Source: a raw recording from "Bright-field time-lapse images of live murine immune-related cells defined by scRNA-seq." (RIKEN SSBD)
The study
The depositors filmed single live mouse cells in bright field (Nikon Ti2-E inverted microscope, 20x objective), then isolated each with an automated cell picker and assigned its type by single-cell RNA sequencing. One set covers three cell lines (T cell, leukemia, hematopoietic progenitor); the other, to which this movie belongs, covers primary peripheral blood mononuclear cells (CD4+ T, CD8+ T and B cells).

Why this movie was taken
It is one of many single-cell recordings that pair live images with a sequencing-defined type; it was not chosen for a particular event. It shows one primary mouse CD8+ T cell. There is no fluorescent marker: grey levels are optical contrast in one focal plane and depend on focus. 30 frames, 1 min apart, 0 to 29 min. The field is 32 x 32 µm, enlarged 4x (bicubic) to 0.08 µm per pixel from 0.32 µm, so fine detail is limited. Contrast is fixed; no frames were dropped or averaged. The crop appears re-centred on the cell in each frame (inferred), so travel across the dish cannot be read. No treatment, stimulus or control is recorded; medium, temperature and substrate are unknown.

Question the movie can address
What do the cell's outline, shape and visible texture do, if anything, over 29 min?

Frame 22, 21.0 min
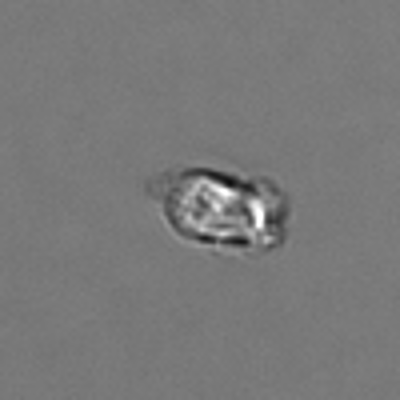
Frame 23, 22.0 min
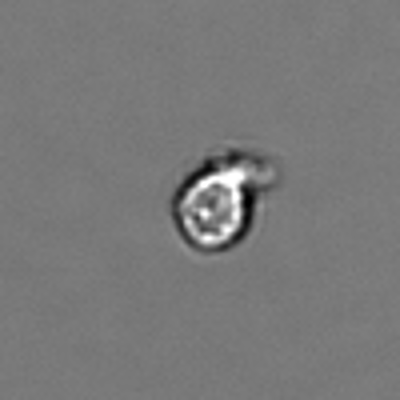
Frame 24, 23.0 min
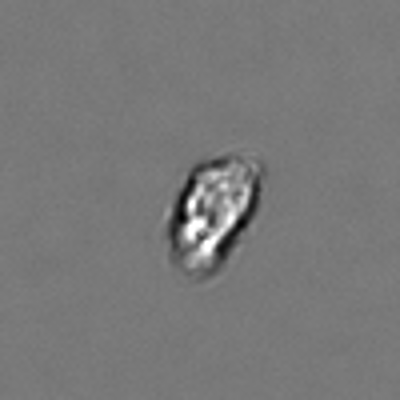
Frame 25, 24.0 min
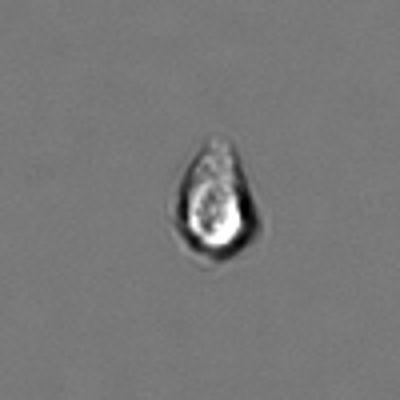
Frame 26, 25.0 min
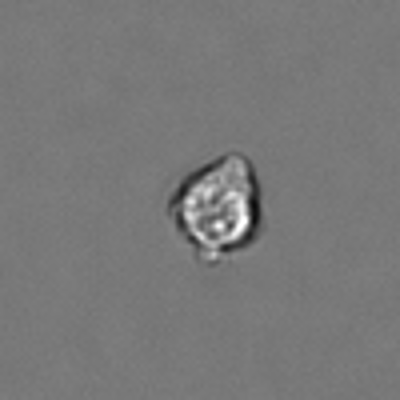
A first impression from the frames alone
Stall, rounding and departure away from the old front within two minutes. Frames show a cell with a broad leading cap (21 min), then a near-sphere with a narrow knob where the cap had been (22 min), then an elongated cell that has left that ground by about 11 um, with the knob side behind (23 min). The shortest step is followed directly by the longest. In leukocytes generally, strong cortical contraction and loss of a front can precede formation of a new one. Inference: the old front became a rear. A tight turn between frames, or an unattached cell carried a short way, could look alike.

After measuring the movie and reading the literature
T cell stalls, draws in, turns and leaps
In one minute-by-minute film a crawling mouse CD8+ T cell nearly stopped and drew in its body, and a minute later was 11 µm away on a course about 115 degrees from the old one, with a small knob trailing near where its front had been; the film cannot show whether that knob was the old front or the old tail swung round.

What the claim most needs cannot be tested here: no frames lie between the one-minute images, and nothing marks front, rear or contact with the dish. Whether the old front became the rear therefore stays open.

What is seen is good. The crop follows the cell, but faint background texture places each frame on fixed ground, and registrations over one to four minutes agree to a pixel. The cell travels at a mean 6.6 µm/min. Up to 21 min its cap led: cap and course both point to 21 degrees. Over the next minute its centre moved 2.5 µm, the shortest of 29 steps. A knob then stood 3.8 µm from the former cap tip and 10.8 µm from the former tail tip. A minute later the cell was 11 µm away, its longest step, almost exactly opposite the knob; the outlines overlap by 1%.

Two parts of the first reading fail. By outline the cell was not a near-sphere: aspect ratio 1.40, with lower values elsewhere in the movie, although its inner body looks round. And it did not leave on the opposite side: the new course is about 116 degrees from the old one, so it left from the flank.

A similar sequence occurs in 1 of 3 other CD8+ cells: its shortest step, 3.4 µm, then 17.4 µm after a 94-degree turn, with a knob trailing. Two CD8+ cells lack it; a round CD4+ cell and a B cell show only jitter. The criterion was set after viewing, and the pairing of extreme steps in the main cell has a shuffle p of about 0.03.

Active turning is most likely, about 80%, since steps follow the cell's long axis beyond shuffling, though one other CD8+ cell supports this only weakly. Passive carrying remains possible: a round cell from the same-numbered plate travelled 5-10 µm/min before stopping, and contrast rises at the stall, so focus or height changed then. The leap's direction differs from that drift.

The knob's position favours a cap remnant. But in the second cell a tail knob appears on another side within a minute, so a swung tail could look the same. Myosin and contraction are untested.

No source paper was found. The nearest paper opened, on neutrophil-like cells reversed by light, already describes stalling and exchange of ends; run-and-stop and sharper turning when slow are known in T cells. What is left is one unstimulated primary CD8+ example with its ends unmapped.

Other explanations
1. Tight turn with the old uropod swung round (about 30%). For: 60 s sampling; in plate8_47 a tail knob at upper left in frame 27 is followed by a similar knob on the right one minute later, so a tail may swing that fast, or there too the ends exchanged. Against: the frame-23 knob is 10.8 µm from the old tail tip and 3.8 µm from the cap tip.
2. Passive carrying of a briefly loosened cell (about 15-20%). For: high contrast from frame 23; a round CD4+ cell from the same-numbered plate travelled about 5-10 µm/min for six minutes, then stopped; four of five T cells have a net downward component, three of the four CD8+ strongly. Against: that drift ran at 63-86 deg, this leap at 137 deg; the leap lies near the cell's axis; steps do not correlate between movies, although the movies may not share a dish, so this is weak.
3. Stage jump, splice or registration error (under 3%). Against: redundant registrations agree; the B cell and the late CD4+ cell stay put.
4. Chance pairing of extremes in an irregular walker: p about 0.03, selected after viewing. One similar case in another cell weakens this, but two other CD8+ cells lack it.

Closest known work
Nearest: PMC8595366 (passages read). HL60 neutrophil-like cells in channels reverse after rear optogenetic stimulation; direction flips at about 27 s, before Cdc42 polarity; cell stalling is among the timed events; it notes that polarised neutrophils often make a U-turn instead of repolarising. Same: stall and change of leading end within a minute or so. Differs: cell line, imposed stimulus, 1D, reporters. Left as new here: only an unstimulated primary CD8+ example, with the end-mapping unproven.
PMC9090490 (passages read): primary mouse cytotoxic T cells in collagen, run-and-stop modes, longer and thinner when running, a turning motif. Differs: 3D, fast imaging; no front-to-rear case in the passages read.
PMC7237209 (passages read): zebrafish T cells, with re-analysed mouse T-cell data, go straighter when fast and turn more when slow. Tracks, in vivo.
PMC2276041 (passages read): non-activated CD4+ T cells in collagen, rapid oscillating random paths, average step about 7 µm/min.
PMC2808253 (passages read): microtubules needed for a stable uropod; frequent turning when disrupted. Drug-treated T-cell line.
PMC5614560 (not opened; title and abstract opening only): lamellar protrusions and direction changes in HL60 cells.

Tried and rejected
Travel unreadable: rejected; registration works in all six movies. One plate8_47 pair (28-29) failed at the first overlap limit and was recovered at a looser one; 27-29 direct equals the chain. Common motion frame by frame: step correlations between movies -0.26 to 0.15, none significant. Frame 23 as the roundest state: no. Stall-then-leap as a general T-cell rule: rejected; lag-1 step correlation is positive in the other motile cells, and 2 of 3 other CD8+ cells lack the event. A third turn in the main movie (frames 26-28) is large, but its second step (6.3 µm) is not a leap.
Could processing have made it? Cropping: the crop moves with the cell, but redundant background registration removes that. Bicubic enlargement cannot move outlines by micrometres. No averaging or frame dropping is recorded. One focal plane: the rounded look and knob could partly be focus or a part out of plane, and this is not excluded. The backgrounds of plate8_47 and plate6_56 match (0.83), so texture repeats between recordings or they share a field; if it is camera-fixed, stage motion would enter all tracks. Not resolved, but two cells barely move for 20 min or more.

